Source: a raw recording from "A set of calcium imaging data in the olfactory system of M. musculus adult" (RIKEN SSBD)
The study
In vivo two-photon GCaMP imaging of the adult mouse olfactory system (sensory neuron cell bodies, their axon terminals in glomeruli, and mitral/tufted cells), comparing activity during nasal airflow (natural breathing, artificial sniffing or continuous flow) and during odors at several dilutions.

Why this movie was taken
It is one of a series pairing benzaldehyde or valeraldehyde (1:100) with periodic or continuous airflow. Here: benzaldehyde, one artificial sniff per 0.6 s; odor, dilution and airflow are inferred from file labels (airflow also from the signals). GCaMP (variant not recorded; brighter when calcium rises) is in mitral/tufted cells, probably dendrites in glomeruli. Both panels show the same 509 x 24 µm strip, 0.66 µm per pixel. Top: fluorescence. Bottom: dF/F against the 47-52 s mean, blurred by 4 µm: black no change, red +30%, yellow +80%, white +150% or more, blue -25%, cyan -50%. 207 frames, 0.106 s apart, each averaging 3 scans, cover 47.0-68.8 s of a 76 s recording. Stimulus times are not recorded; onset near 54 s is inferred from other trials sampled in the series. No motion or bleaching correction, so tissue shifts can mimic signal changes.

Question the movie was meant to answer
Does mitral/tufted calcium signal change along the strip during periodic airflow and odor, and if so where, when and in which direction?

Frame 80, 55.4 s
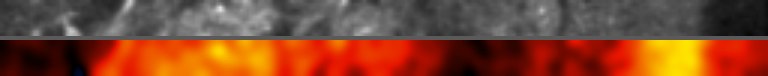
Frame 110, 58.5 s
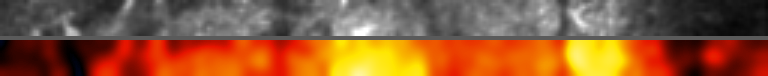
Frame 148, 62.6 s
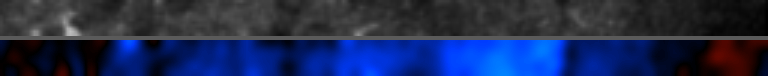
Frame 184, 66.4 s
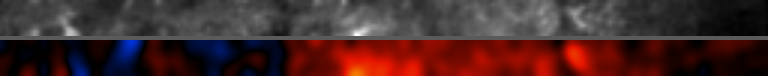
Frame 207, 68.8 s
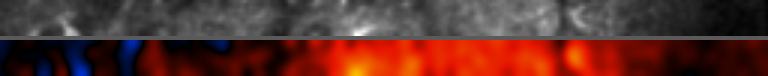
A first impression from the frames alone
Airflow responses return larger than before odor in some units only. Seen: late sniff peaks reach about 40% in the airflow-driven stretch, against about 25% before odor. The middle patch swings about 56 points from trough to peak against 33, while the first odor leader shows no gain. The excess persists to the last frame, about 8 s after the presumed odor end. Inference: one odor episode may transiently and selectively increase sniff gain through rebound, enhanced release, reduced inhibition or neuromodulation. Local swing, rather than level alone, is larger, and swing is less sensitive to an added constant offset. Lateral drift near bright processes inflates some spots, but the gain covers whole stretches.

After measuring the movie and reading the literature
After an odor, some airflow responses grow
In one strip of a mouse's smell center, a spot that pulses with each puff of air pulsed about 1.6 to 1.9 times as strongly for several seconds after an odor in four of four pulsed-air trials, while a neighboring spot pulsed less, but no odor-free control or airflow record exists to show why.

No odor-free trial and no airflow trace exist, so what follows establishes a change after the odor period, not its cause.

The strip pulses with artificial sniffs of 0.6 s. When odor ends it dims for 1-2 s, then pulsing returns. The reader said it returns larger in some places only, and it does. In the main movie per-sniff swing rises 1.62-fold in the middle patch and 1.19-fold in the airflow-driven stretch; the first odor leader falls to 0.84. Registration leaves these ratios unchanged, two-harmonic fits agree, and the same measure across two halves of the pre-odor period gives 0.97-1.02 in middle and airflow. The color map gives the reader's own values.

It repeats in 4 of 4 periodic trials: middle 1.62-1.89, airflow 1.11-1.26, leader 0.63-0.84. These are two trials each of two odors in one field, so one animal. The 2 continuous-airflow trials cannot test gain, because there is little pulse; their middle patch level returns to within -0.04 to +0.10 of baseline.

Timing argues against lingering odor. Odor advances pulses in the middle and airflow regions by 52-71 ms, but late pulses fall within -8 to +28 ms of pre-odor timing in 4 of 4 trials. The strand patch is less clear, with a 21-45 ms delay.

Evidence also runs against a pure gain. Level rises with swing, correlating at 0.94-0.98 during recovery in these regions, and the two share a spatial profile. At matched mean level the middle gain is 1.25-1.54 and the airflow gain 1.07-1.15; at matched trough the middle gain is 1.51-1.69. So a raised baseline, or indicator nonlinearity, may supply part of the late increase but not all. Shortly after odor, two trials show no middle gain yet.

A valve-linked rise in airflow remains the strongest rival (20%). It must explain why the leader weakens in 4 of 4 and why the strand gain is larger after benzaldehyde (1.80, 2.31) than after valeraldehyde (1.23, 1.34). I put a neural change at 55%. Rebound, reduced inhibition, enhanced release, neuromodulation and rest from adaptation are all untested. 'Transient' rests on file order; the recording shows a plateau.

The nearest paper opened, PMC3027679, shows airflow patterning of mitral/tufted cells; a post-odor increase of it was not among the passages found. PMC3610170 shows that larger sniffs can mimic offset responses. The afterimage paper PMC3761593 and the suspected source could not be read, so novelty is provisional. A blank valve switch with recorded airflow, imaged for a minute, would decide.

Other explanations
1. Airflow increases after odor-valve reset (about 20%). FOR: no flow trace, no blank; middle and airflow change alike after both odors, as a valve effect would. AGAINST: leader loses in 4 of 4 (0.63-0.84); strand gain is larger after benzaldehyde (1.80, 2.31) than valeraldehyde (1.23, 1.34), though only 2 trials each; no similar level rise in 2 continuous trials. Unequal flow sensitivity plus odor adaptation of the leader could rescue it.
2. Residual odor (about 12%). FOR: level rises; odor drives the middle patch; strand late phase is 21-45 ms later than pre-odor, not purely airflow-like. AGAINST: leader loses; swing grows and does not decay; middle/airflow phase returns near its pre-odor value, not the odor-advanced one.
3. Calcium-indicator nonlinearity on a raised baseline (about 8% as sole cause; a contribution is likely). FOR: mean and swing correlate 0.94-0.98. AGAINST: gain at matched mean and matched trough in 4 of 4.
4. Motion, focus, bleaching, offset, display (about 5%). AGAINST: registered gains unchanged; swing ratio ignores offset; null ratios near 1. Axial shifts are not excluded; val54/55 show 1 px vertical drift.
Neural sub-rival: rest of the airflow pathway during depression, then recovery from adaptation. AGAINST: swing plateaus over about 4 s of renewed sniffs. Not separable from central change.

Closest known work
Nearest opened: PMC3027679 (passages): in rat, mitral/tufted cells take respiratory patterns from airflow without odor. Same: airflow drive. Different: passages found report no increase after odor. Left as new: a post-odor increase of that response in some places and decrease in another.
PMC3610170 (passages): apparent offset responses in awake mice arise from sniff bursts and larger sniffs at offset (1.27x). Same: larger activity after odor; it supports the airflow rival. Different: here sniff rate is fixed (about 1.67 Hz before and after), but sniff amplitude is unmeasured.
PMC3578271 (passages): OFF responses in 3% of juxtaglomerular cells and 2% of glomerular regions. Different: transient offset events.
PMC8059884 (passages): some glutamate inputs to mitral/tufted cells return slowly after odor. Different: not larger airflow cycles.
PMC6397952 (passages): responses to concentration decrements, sniff time scale.
PMC5056313 (abstract; passages): burst input depresses mitral-to-granule synapses in slices; possible mechanism only.
PMC7378796 (passages): respiration locking; no post-odor gain in passages found.
Not openable: PMC3761593 (Patterson 2013, odor afterimage in bulb). From title and memory, mitral activity outlasts odor; the nearest concept, and its text could reduce novelty.

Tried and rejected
Could processing make it? Each frame averages 3 scans and a sniff spans only 5.65 frames, so peaks are blunted alike before and after; inferred sniff rate barely changes (1.670-1.678 Hz) and two-harmonic fits give the same gains. Gray contrast is fixed; no black clipping in the regions and 0.05% saturated pixels. The 47-69 s excerpt hides decay and the next minute, so duration is unknown. The blurred, baseline-divided color map was bypassed with linearized gray; its offset changes percentages, not swing ratios.
Also rejected: lateral drift, pre-odor trend, simple additive offset, gain following odor response size (r only 0.22-0.53, leader an exception).
Dropped from my first draft: use of the right region as odor-dependent evidence, since it gives 1.50 in a null split. Registration failed once on a library argument and was redone.

